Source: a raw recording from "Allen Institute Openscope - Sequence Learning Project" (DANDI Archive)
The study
Head-fixed mice on a running wheel passively watch three 2 s natural movie clips (A, B, C) while several visual cortical areas are imaged by two-photon microscopy. It asks whether cortical neurons come to predict a learned sequence, and whether this is common to several areas.

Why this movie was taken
It is one of many recordings, not chosen for its content. It covers repeats 65-75 of 500 of the fixed A-B-C order, 6 min into a training session, with one earlier training session on record. Awake female mouse 687158, 128 days old, Cux2-CreERT2;Camk2a-tTA;Ai93; posteromedial visual cortex (PM), 291 µm deep. GCaMP6f in upper-layer excitatory neurons brightens when a cell fires. Left: fluorescence, fixed contrast. Right: same field as dF/F over each pixel's median in this clip, 0% black to +69% white. Flickering speckle is noise. Clips run back to back: A starts at 0.8 s, B at 2.8 s, C at 4.8 s, then every 6 s. Mean running speed per 3 s bin is 0-15 cm/s, highest at 39-45 s and 0 from 45 s. 142 frames over 59.32 s, about 0.42 s apart, each averaging 4 raw frames; 1.17 µm per pixel. Motion-corrected by the authors, cropped, shrunk and smoothed; single spikes are not resolved.

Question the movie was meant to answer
Which cells change brightness, when, and is there any relation to the clips, their order or running?

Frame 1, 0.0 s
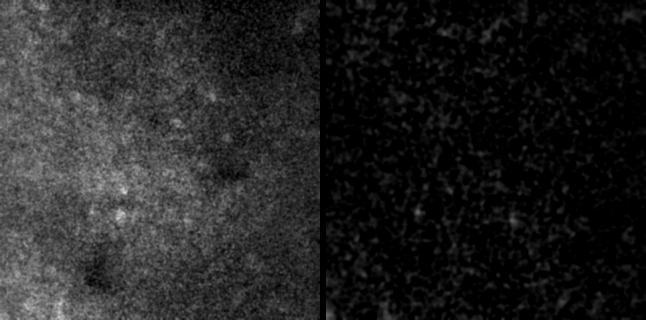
These are upper-layer excitatory neurons of mouse PM, a higher visual area that receives input from primary visual cortex and also from other cortical areas and the thalamus. When a neuron fires, calcium enters through voltage-gated channels and binds GCaMP6f, which brightens within tens to hundreds of milliseconds and fades more slowly, so each signal here is a smoothed trace of recent spiking. At 291 µm the plane probably lies in deep layer 2/3 or near layer 4. Dendrites and axons pack the space between somata and give the diffuse haze, while the few compact bright spots are probably somata or thick processes; the unlabelled dark patches are probably blood vessels.

The experiment asks whether repeated A-B-C exposure makes these cells anticipate the next clip as well as respond to the current one. Running and arousal can also change visual cortical activity, so they are competing explanations.

Clip C is in its last 0.8 s, and the population is near its baseline: dF/F is mostly speckle, with only a couple of small, weak spots at faintly bright sites in the raw image. Resting brightness reflects indicator level and optical access as well as firing, so the brightest spots need not be the most active cells.

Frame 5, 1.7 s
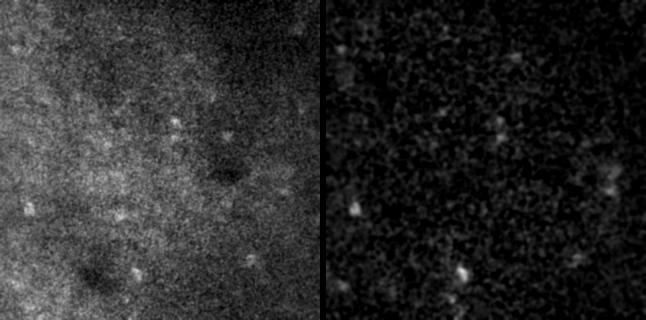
A small, changing set of PM neurons becomes active as clip C gives way to clip A. A cell cut by the lower-left corner of the field is brightest at 0.4 s, late in C, and back near baseline by 1.3 s. One cell near the top rises weakly at 0.4 s, peaks around the switch and is gone by 1.3 s. Two upper-central cells flash at 1.3 s and have largely faded a frame later, as expected for GCaMP6f after a brief burst. The cell beside the lower dark patch instead climbs from 0.8 to 1.7 s, probably because it keeps firing and calcium accumulates. A cell at the left edge also strengthens by 1.7 s, when weaker spots appear centrally and toward the right.

The diffuse haze between the cells also rises, by roughly 10% across the whole field at 1.7 s. Firing across the dense neuropil could do this during A, but a shift of the imaging plane would look similar, because the dark vessel patch brightens too.

This staggered, sparse activity would fit neurons tuned to different moments of the clip, but spontaneous firing or arousal could produce it too. The early risers could be late C responses, anticipation of A or chance; only recurrence at later repeats can start to separate these.

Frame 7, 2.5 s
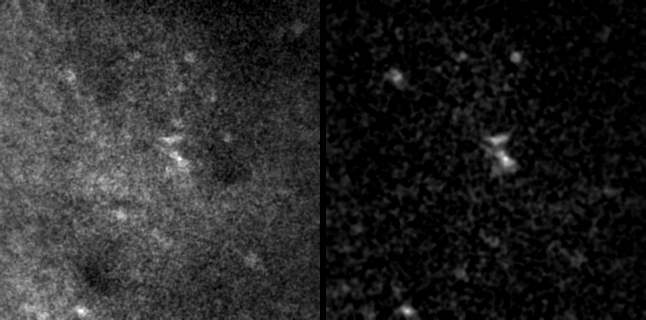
The active ensemble turns over late in clip A: the neurons that led at 1.7 s fall back while others take over. The cell beside the lower dark patch dims at 2.1 s and is almost at baseline by 2.5 s, so its rise was a burst rather than lasting firing, and the left-edge cell also fades. An upper-left cell appears at 2.1 s and persists, an upper cell peaks then and weakens, and a cell near the bottom edge is bright only at 2.5 s.

The strongest new signal is an elongated, angled structure near the centre, probably a soma with adjoining dendrites, or several overlapping processes filling with calcium. It changes from a streak into two bright parts as the neighbouring dark patch softens, so a brief shift of the imaging plane may contribute.

Such turnover would suit cells tuned to successive movie features, but one pass cannot exclude chance, and nothing here yet indicates anticipation of B.

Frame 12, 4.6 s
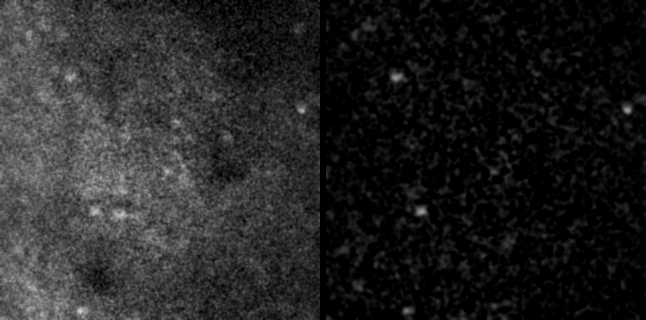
PM hands activity to a new set of neurons around the A-to-B switch, and most of that set is quiet by the end of B. A compact cell just below the elongated structure is the brightest cell at 2.9 s, stays active to 3.8 s and is gone by 4.6 s. One brief burst should fade sooner with GCaMP6f, so it probably kept firing. The elongated structure fades by 3.4 s, leaving a small spot that lasts to 4.2 s.

Below and to the left, two neurons flanking a steadily bright cell take turns: the right one at 2.9-3.4 s, the left one strongest at 3.8-4.2 s. The cell between them shows little dF/F, so its brightness does not report extra firing. A right-edge cell appears only at 4.6 s, just before C.

The upper-left cell stays active across the switch, which argues against simple tuning to one clip moment. The 2.9 s onset lies too close to the switch to separate a late A response, anticipation or a fast B response; repeats must decide.

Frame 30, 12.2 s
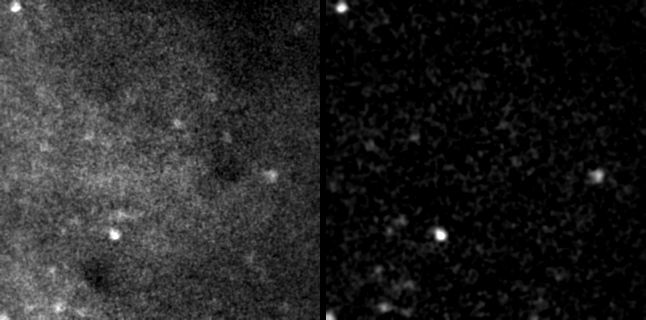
Different PM ensembles fire on successive passes of the same clips, so most activity here is not locked to clip time. At 5.5 s, 0.7 s into C, at least six cells light up together, including the compact central cell and the left flanking cell carried over from B; most have faded by 6.3 s. A cell near the lower-left corner stays bright from 5.9 s through A to about 8.8 s, so it keeps firing across the switch. The strongest burst of the next A belongs to an upper-central cell, which fires from 8.0 s, 1.2 s into the clip, and fades in early B.

Mid-B (9.7 s) leaves only a few weak cells. The compact central cell and left flanking cell, active at this phase last time, stay at baseline, which weakens a fixed tuning to B. The right-edge cell, active late in B before, now peaks around the C-to-A switch (6.7 s). The cell cut by the extreme lower-left corner is bright in both C passes (5.5-6.7, 11.8-12.6 s), as it was late in C at 0.4 s; it is weaker in A and B, so it becomes a C candidate.

A far-right cell is already bright at 10.5 s, 0.3 s before C, and persists through it. A cell below the steadily bright cell fires twice within C, at 10.9 s and again at 12.2 s. Neither was strongly active in the previous C, so anticipation of C is unproven. Variable responses, arousal or spontaneous firing remain possible.

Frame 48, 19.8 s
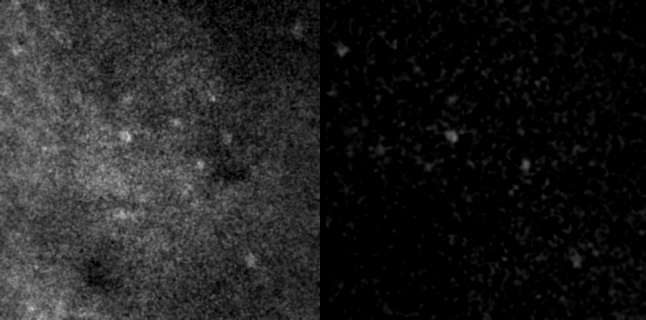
PM activity keeps moving among sparse groups of neurons, with only partial agreement from one C pass to the next. A pair of adjacent left-hand cells starts at 12.6 s, just before A, peaks at 13.0 s and is largely quiet by 14.7 s. The bright cell below the steadily bright cell fades through early A, as does the far-right cell; neither clearly returns during the next C.

The cell near the lower-left corner dominates the next C. It is bright from late B (16.4 s), dips at 17.2 s, rises again at 17.7-18.1 s and fades in A, so it fires in at least two bouts. It was also active in the two earlier C passes, yet each time it ran over into a neighbouring clip or was weak.

The top-left corner also brightens in C again, but as two spots about 8 µm apart: the one seen at 12.2 s returns only at 18.1 s, while its neighbour fires at 16.8-17.2 s. The extreme lower-left corner cell stays quiet this time, weakening its C link.

The upper cell that flashed at 1.3 s fires twice, peaking early in B (15.1 s) and early in C (17.2 s) with a return to baseline between, so one clip phase does not explain it. A central cell bursts at 18.9 s, 0.1 s into A, and is weak by 19.8 s. Spontaneous firing or changing arousal probably contributes, and anticipation remains unsupported.

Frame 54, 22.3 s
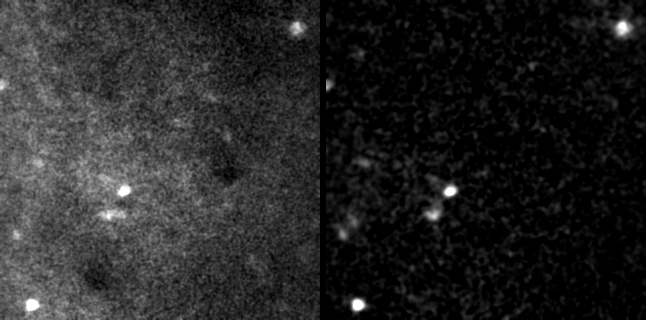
A few PM neurons begin firing strongly during B, after the activity seen in A has died down. A cell close to the lower-left corner, different from the one that fired across the last C, does so in two bouts: it brightens late in A (20.2 s), decays by 20.6-21.0 s, then rises much higher at 21.5 s. The dip shows that the second rise is new firing rather than leftover calcium, and that the cell is not confined to B.

Two cells left of centre light up together by 21.5 s, 0.7 s into B, and remain bright to 22.3 s, probably through repeated spiking. One lies just above the steadily bright cell and the other beside it; the second is about 17 µm from the left flanking cell of the first B, so it is a different neuron, and neither clearly fired in the earlier B passes.

Late in B, at 22.3 s, three more sites appear: a left-edge cell, a dim cell to the left of the lower dark patch, and a top-right cell, faint at 21.9 s, that fires strongly. The onset of the top-right cell precedes C by 0.5 s, but a late-B response or spontaneous burst would look the same as anticipation.

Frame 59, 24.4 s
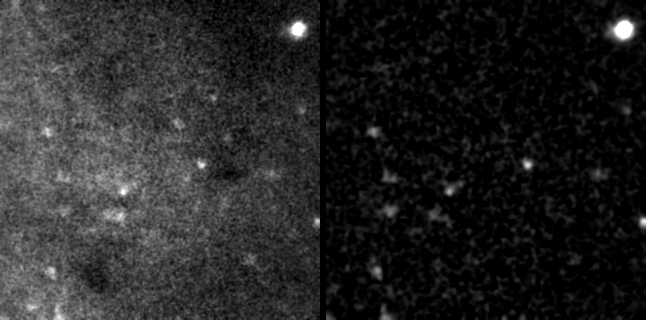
PM activity passes from the B ensemble to a different set of neurons during C, with one cell bridging the switch. The top-right cell strengthens before C starts at 22.8 s and is still intensely bright at 24.4 s. GCaMP6f would fade after a single burst, so the cell probably keeps firing through most of C. Its late-B onset would suit anticipation, but no comparable response was noted in earlier C passes, so a spontaneous bout is at least as likely.

The cell close to the lower-left corner decays to near baseline by 24.0 s, and the two cells left of centre fade more gradually, suggesting their firing slows or stops around the switch. A weaker cell farther left is active from 23.1 s, and one at the bottom edge from 23.6 s, 0.8 s into C. At 24.4 s a central cell lights up, the same neuron that burst at 18.9 s; both bursts fall within half a second of the C-to-A switch, a coincidence worth testing. A cell cut by the right edge also peaks at 24.4 s; it lies more than 100 µm from the right-edge cell seen in late B and early A, so it is a different neuron.

A top-left corner spot flashes only at 23.1 s, 0.3 s into C. This matches the timing of the spot active at 16.8-17.2 s, which gives that site modest support as a C responder.

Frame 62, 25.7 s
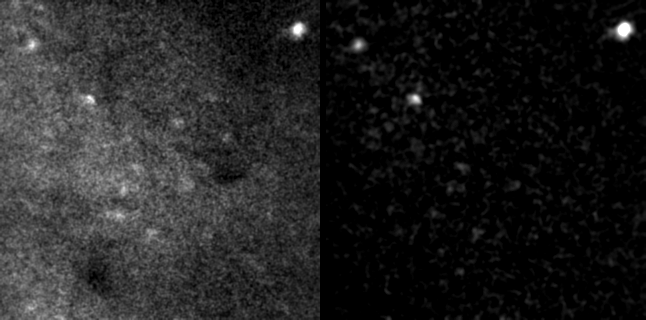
PM's late-C ensemble falls quiet around the C-to-A switch at 24.8 s, and different neurons become active in A. The right-edge and lower-left cells are near baseline by 24.8 s, and the central cell by 25.2 s, fading quickly enough to suggest brief bursts. A weaker cell on the left begins at 24.4 s, peaks at 24.8 s and is gone a frame later. It is one of the pair that fired at 12.6-13.0 s, so it has now been active at two C-to-A switches, though not at the one between. A small axial shift could exaggerate the synchronous loss of the others.

A cell below centre flashes at 25.2 s. Two upper-left neurons, about 90 µm apart, then light up together at 25.7 s, 0.9 s into A. Shared visual drive could recruit them, but so could a spontaneous population event; the next A, from 30.8 s, offers a test.

The top-right cell stays intense, only slightly reduced, from 22.3 s in late B through all of C and into A. That outlasts a clip, so it probably reflects prolonged firing in a sustained bout rather than tuning to one clip moment, which weakens anticipation of C.

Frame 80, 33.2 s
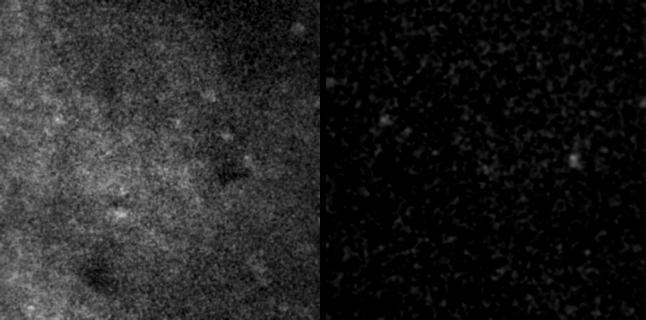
PM neurons keep handing activity from one small group to another through a whole sequence, and the field is then nearly quiet by mid-A (32.0 s). The strongest burst comes from the upper-central site that fired in A at 8.0-8.8 s: it switches on at 26.1 s, 1.3 s into A, and fades through B. The similar timing makes it an A candidate, although the two intervening A passes drew no such response. The cell close to the lower-left corner fires with it.

The top-right cell fades gradually across B, C and the next A, far more slowly than GCaMP6f usually decays after a brief burst, so its firing probably tapers off. It shows no renewed rise before C at 28.8 s, further weakening anticipation.

Late in B (28.2-28.6 s) the cell just above the steadily bright cell fires again, as does the dim cell left of the lower dark patch, which was active at 22.3 s, at nearly the same phase. Through C and into A, the left-hand cell active at the C-to-A switches of 12.8 and 24.8 s is bright from 29.0 to 31.1 s, so its firing is not confined to the switch. The two upper-left neurons of 25.7 s do not reappear in the next A, which weakens a fixed response to A. The quiet of mid-A is broken only by a cell cut by the right edge (32.0-32.4 s) and by another left-hand cell, which fired at the previous A-to-B switch and returns around this one (32.4-32.8 s).

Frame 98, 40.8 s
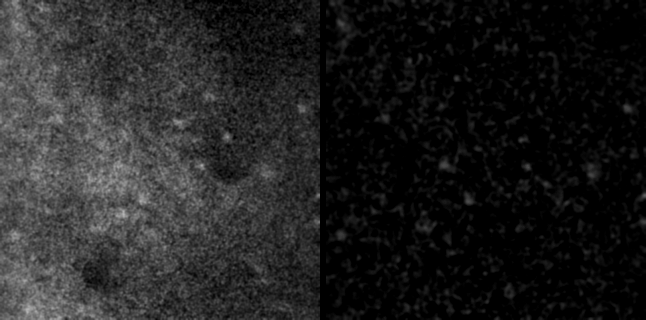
PM neurons fire in strong but brief local groups around the B-to-C and C-to-A switches, then activity thins to weak, scattered cells as running speeds up. A left-edge cell is intensely active late in B (34.5 s), with a weaker neighbour. The edge cell dips and then brightens again in mid-C, so it fires at least twice, and both fade by 37.0 s. The bottom-edge cell that fired in mid-C at 23.6 s is strong again at 35.8-36.6 s, from 1.0 s into C, which makes it a C candidate; it shows only a weaker return in A (37.9 s).

The steadily visible cell above the right-hand dark patch switches on at 36.2 s, 0.6 s before A, and stays bright to 37.4 s. Its onset therefore precedes A, as a late-C response, anticipation or a spontaneous bout would. Several upper cells join it at 37.0 s, and all are near or at baseline by 38.3 s.

During faster running (39.5-40.8 s) few cells appear, all fairly weak. The upper right-edge cell, first seen late in B at 4.6 s, fires separate bursts at 39.1 and 40.4 s. The dim cell left of the lower dark patch also returns at 40.4 s, its third late-B response after 22.3 and 28.2 s, so it is the most consistently timed cell so far. Running brings no obvious population-wide increase here, although the dark patches change shape, so a plane shift could hide or mimic weak responses.

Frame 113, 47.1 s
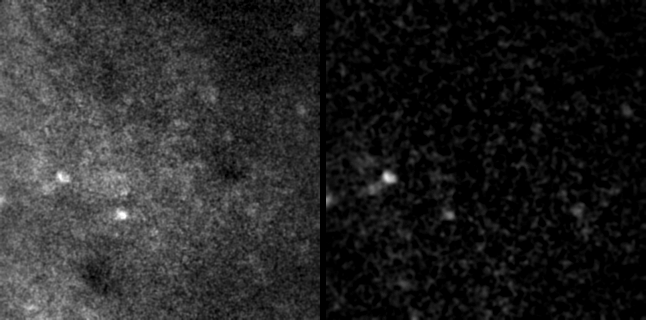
A few PM neurons fire strongly but briefly while the mouse is still running, and different neurons take over after it stops. The central cell beside the right-hand dark patch becomes intense at 42.5 s, 0.3 s before A, and is almost at baseline by 43.8 s. It also burst near the switches at 18.8 and 24.8 s, so late-C tuning, anticipation of A or a response to the change all gain some support, although most switches left it silent. The extreme lower-left corner cell returns late in C at the same time (42.1-42.5 s), after missing several C passes.

The upper-central site is equally intense at 43.8 s, 1.0 s into A, and fades into B. It fired at a similar phase at 8.0 and 26.1 s, so it remains an A candidate. The thinning of activity in the last note was therefore not a steady effect of running.

The cell above the dark patch that was active around the previous A onset does not rise now, which weakens a reliable response or anticipation of A. The upper right-edge cell rises from 42.5 s, fires through early A, falls silent at 45.0 s and returns late in B; such recurrent bouts match no single clip.

With the mouse still, two left-hand cells appear separately, early in B and then early in C (47.1 s). The steadily bright cell brightens from 45.4 s and peaks late in B (46.7 s), probably a modest bout of firing. Stopping does not silence this turnover.

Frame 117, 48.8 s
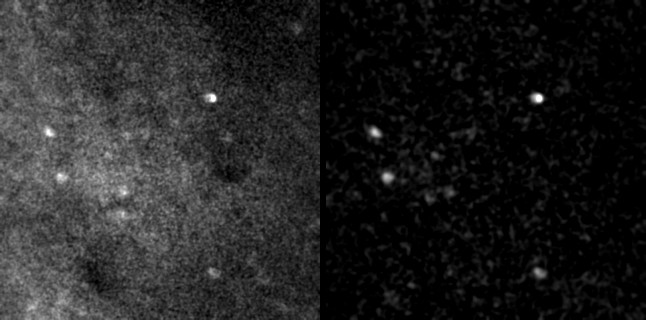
PM builds a new ensemble late in clip C with the mouse still, so running cannot be driving it. The left-hand cell already active at 47.1 s dims by 47.5-48.0 s, then brightens again at 48.4 s. That rebound means renewed spiking, not lingering calcium, so the cell fires at least two bouts within C. The cell above it switches on abruptly at 48.4 s, 0.4 s before A, and is only slightly dimmer at 48.8 s. It is the left-hand cell that fired around the C-to-A switches of 12.8 and 24.8 s and across the one at 30.8 s, so late-C tuning or anticipation of A gains support, though it missed most other passes.

An upper cell right of centre also begins at 48.4 s and strengthens by 48.8 s, when a lower-right cell first appears. The upper cell's onset precedes A, which starts at 48.8 s; late C tuning, anticipation of A or a spontaneous event would all fit, and the next switch, at 54.8 s, can test this.

The cell just above the steadily bright cell is active at 48.0-48.4 s and then fades; it fired in late B before, so it is not tied to this phase. The steady cell dims meanwhile, probably because its own late-B bout is ending, although a small plane shift may contribute.

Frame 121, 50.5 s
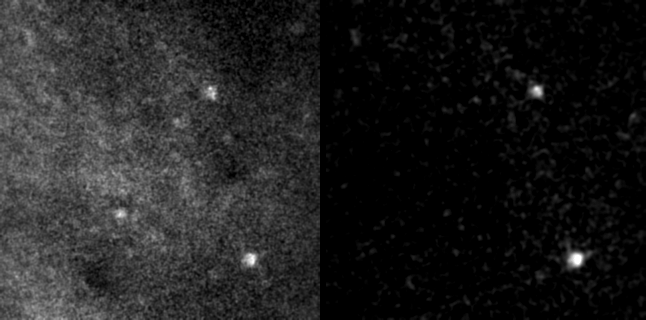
PM's late-C ensemble shuts down during the first second of A, and a new strong burst begins late in the clip, all with the mouse still. The two left-hand cells drop sharply by 49.2 s and are gone at 49.6 s, while the upper cell fades to near baseline by 50.1 s, as expected if their spiking ended near the switch. The lower-right cell instead peaks at 49.2 s and then decays. A left-edge cell (49.2 s) and the upper right-edge cell (49.6 s) each flash briefly.

After a near-silent 50.1 s, another lower-right cell, about 50 µm away, goes from barely visible to intense at 50.5 s, 0.3 s before B. It was weakly active late in A at 20.2 s, but also fired in C (5.5 s) and late B (16.4-16.8 s), so late-A tuning or anticipation of B gains little; spontaneous bursting fits as well. The upper site also rebrightens, displaced by about 10 µm, so an adjacent cell probably fires this time.

On the left, the background falls and one steadily visible cell fades, so a plane shift may deepen the apparent silence.

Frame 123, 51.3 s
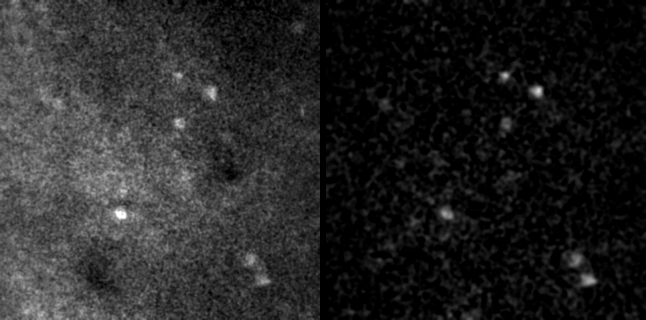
PM's late-A burst fades as clip B begins at 50.8 s, and neighbouring neurons take over with the mouse still. The intense lower-right cell is already dimmer at 50.9 s and weak by 51.3 s, a decay that suits GCaMP6f after a brief burst. Its fading signal looks ring-like, as expected if the indicator fills the cytoplasm around a dimmer nucleus. The cell just below it, barely visible at 50.9 s, is clearly active at 51.3 s, 0.5 s into B. It lies about 60 µm from the lower-right cell that fired around the C-to-A switch, so a different neuron has joined.

The upper cell stays bright across the switch, so it probably keeps firing. A smaller cell beside it appears by 50.9 s, only 0.1 s into B. Each frame averages about 0.4 s, so a fast response to B, firing at the switch and anticipation cannot be told apart.

The steadily bright cell dims to its usual resting level at 50.9 s, then returns sharp and brighter together with another steadily visible cell, while the haze around them rises too. A returning focal plane could explain part of this, and new spiking the rest.

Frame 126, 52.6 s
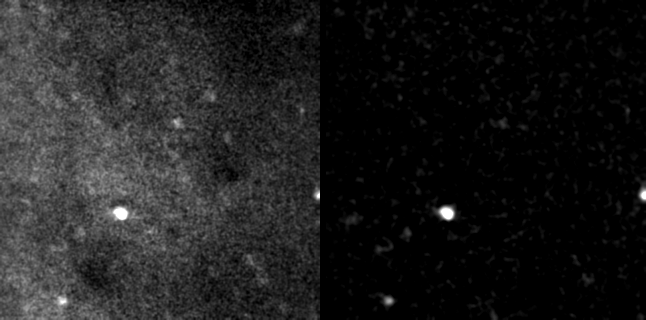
The steadily bright neuron now fires strongly during clip B, while the mouse is still. It jumps to the strongest signal in the field at 51.7 s, 0.8 s into B, and stays intense to 52.6 s, so it probably spikes repeatedly. The surrounding tissue shows no comparable rise, which makes a focal shift an insufficient explanation; the brightening at 51.3 s may have been the start of this bout. The cell also brightened, more weakly, late in the previous B (46.7 s), but showed little dF/F during the first B, so any B response is unreliable.

The upper and lower-right neurons fade as their bursts end. The upper-central site peaks at 51.7 s and is nearly quiet by 52.6 s; this burst in B weakens its link to A. A cell near the lower-left corner is active from 52.2 s.

A cell cut by the right edge appears at 52.2 s and is intense by 52.6 s, before C at 52.8 s. It lies about 100 µm from the upper right-edge cell of 4.6 and 46.3 s, so it is another neuron and not a repeat of that late-B activity. It fired more weakly in C at 41.6 s, rising from C onset. Late-B tuning, anticipation of C and a spontaneous bout all remain possible.

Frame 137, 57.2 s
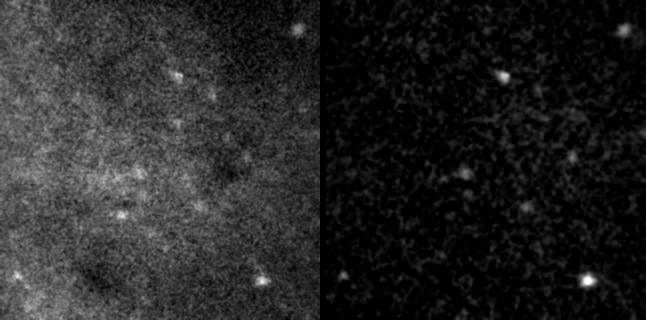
PM's B ensemble shuts down during C, and a new group builds across the A-to-B switch while the mouse is still. The steadily bright neuron and the right-edge cell lose most of their signal by late C and are near baseline by 55.5 s.

The top-right cell is bright by 53.4 s, peaks at 54.3 s and fades through A into B. This resembles its earlier long bout, but it starts in C rather than late B, arguing against anticipation of C. The bottom-edge cell of 23.6 and 35.8 s fires for a third time in C (53.8 s), 0.9 s into the clip. The shared phase supports C tuning, though most C passes left it quiet; its neighbour follows late in C. The upper cell active before the last A onset does not return, so that test fails for anticipation of A, and the central and left-hand cells seen at earlier C-to-A switches also stay quiet.

A lower-right cell rises late in A (56.4 s) and is strong 0.3 s into B. It is the cell that came on early in B at 51.3 s, not the one that burst at 50.5 s, about 27 µm away. At 57.2 s the small upper cell that appeared at the last A-to-B switch (50.9 s) joins it. Two cells have thus recurred at consecutive switches, which would suit a response to the change, B tuning or, for the lower-right cell, anticipation. Several weak cells also appear, but a broad rise in speckle makes them uncertain.

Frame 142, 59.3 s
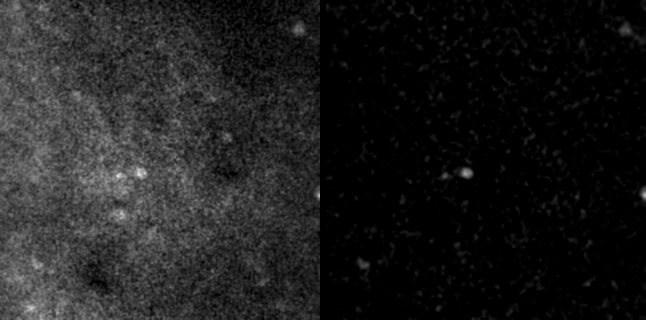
PM's early-B ensemble winds down and the field goes quiet, until a right-edge neuron fires strongly just before clip C, with the mouse still. The lower-right cell loses its signal stepwise and is barely visible by 58.5 s, a decay expected once a strong burst stops. The small upper cell is gone by 58.1 s, while the top-right cell's long bout tapers to a weak residue.

The right-edge cell jumps from nothing at 58.1 s to intense at 58.5 s, about 0.4 s before C, and dims by 59.3 s, so C did not trigger it. It is the cell that came on late in B at 52.2 s, so it has now fired late in two consecutive B passes, which supports late-B tuning or anticipation of C. Before that it was quiet late in B, with one bout rising from C onset at 40.8 s, and the crop edge cuts it, so two passes could still agree by chance.

A central cell, weakly active early in B and then silent, fires again around C onset and strengthens by 59.3 s beside a fainter neighbour. Overall, sparse, variable turnover dominates; a few cells repeat their clip phase on a minority of passes, and anticipation remains unproven.

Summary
Excitatory neurons in PM fire in sparse, changing groups. Spiking lets in calcium that GCaMP6f reports as a rapid rise and slower fade, so each bright soma marks recent firing. Activity was low late in C (0.0 s), then passed among small groups across the A and B clips (1.7-4.6 s). At least six cells fired together early in the next C (5.5 s), and an upper-central site burst in A at 8.0-8.8, 26.1 and 43.8 s. Bouts ranged from about a second, as in two upper-central cells (1.3 s), to many seconds: the top-right cell fired from late B (22.3 s) through C and faded across the next A. The field was nearly quiet around 20.6, 40.0 and 50.1 s. Strong bursts occurred during running (42.5-43.8 s), and turnover continued after the mouse stopped at 45 s. A lower-right cell burst late in A (50.5 s), the steadily bright cell fired in B (51.7-52.6 s), and a right-edge cell fired just before C (52.2 and 58.5 s).

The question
Partly. The movie shows which cells brighten and when, but establishes no reliable link to clips or order. A few cells did repeat their phase, each on a minority of about ten passes: a dim left-hand cell late in B (22.3, 28.2, 40.4 s), a bottom-edge cell in mid-C (23.6, 35.8, 53.8 s), a corner cell in C (0.4, 5.9, 12.2, 42.5 s), a central cell near the C-to-A switch (18.9, 24.4, 42.5 s) and a left-hand cell near it (13.0, 24.8, 48.4 s, and across it at 29-31 s). The upper-central site favoured A but also fired in B (51.7 s). The dim late-B cell is the strongest case; its timing is hard to get by shuffling passes. Across all active sites, agreement between passes only modestly exceeded chance, and a random-order recording from the same mouse also yields occasional apparent matches at a 6 s period. Two right-edge cells about 100 µm apart fire late in B, one at 4.6 and 46.3 s and the other at 52.2 and 58.5 s, so neither is consistent. Late-clip tuning and anticipation look alike with a fixed order. Running shows no simple relation: activity was weak at 39.5-40.8 s, strong at 42.5-43.8 s, and continued at rest. In other work, faster running often goes with lower activity in PM (PMC8967903), so an increase need not be expected.

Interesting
1. The top-right cell stays active for many seconds (22.3 s to about 32 s; again from 53.4 s), outlasting single clips. This could reflect persistent firing or slow input from arousal. I am fairly sure of the duration, not the cause; slow calcium clearance or drift could contribute. Cell-attached recording during imaging, with pupil tracking, would test this.

2. Neighbouring neurons, about 20-35 µm apart, sometimes fire together (12.6-13.0, 21.5 s) or in turn (50.5-51.3 s). They may share input or connections, but chance and signal spreading between adjacent cells are possible. I am unsure. Comparing pairwise correlation with distance against time-shuffled traces, after neuropil subtraction, would help, followed by paired recordings.

3. The steadily bright neuron shows little dF/F early on, brightens modestly late in B (46.7 s), then fires strongly in the next B (51.7-52.6 s). Its resting brightness may reflect high indicator level or steady firing rather than poor health. The late burst is clear; its baseline is affected by plane shifts. Full-session traces and a structural red label to track depth could separate these.

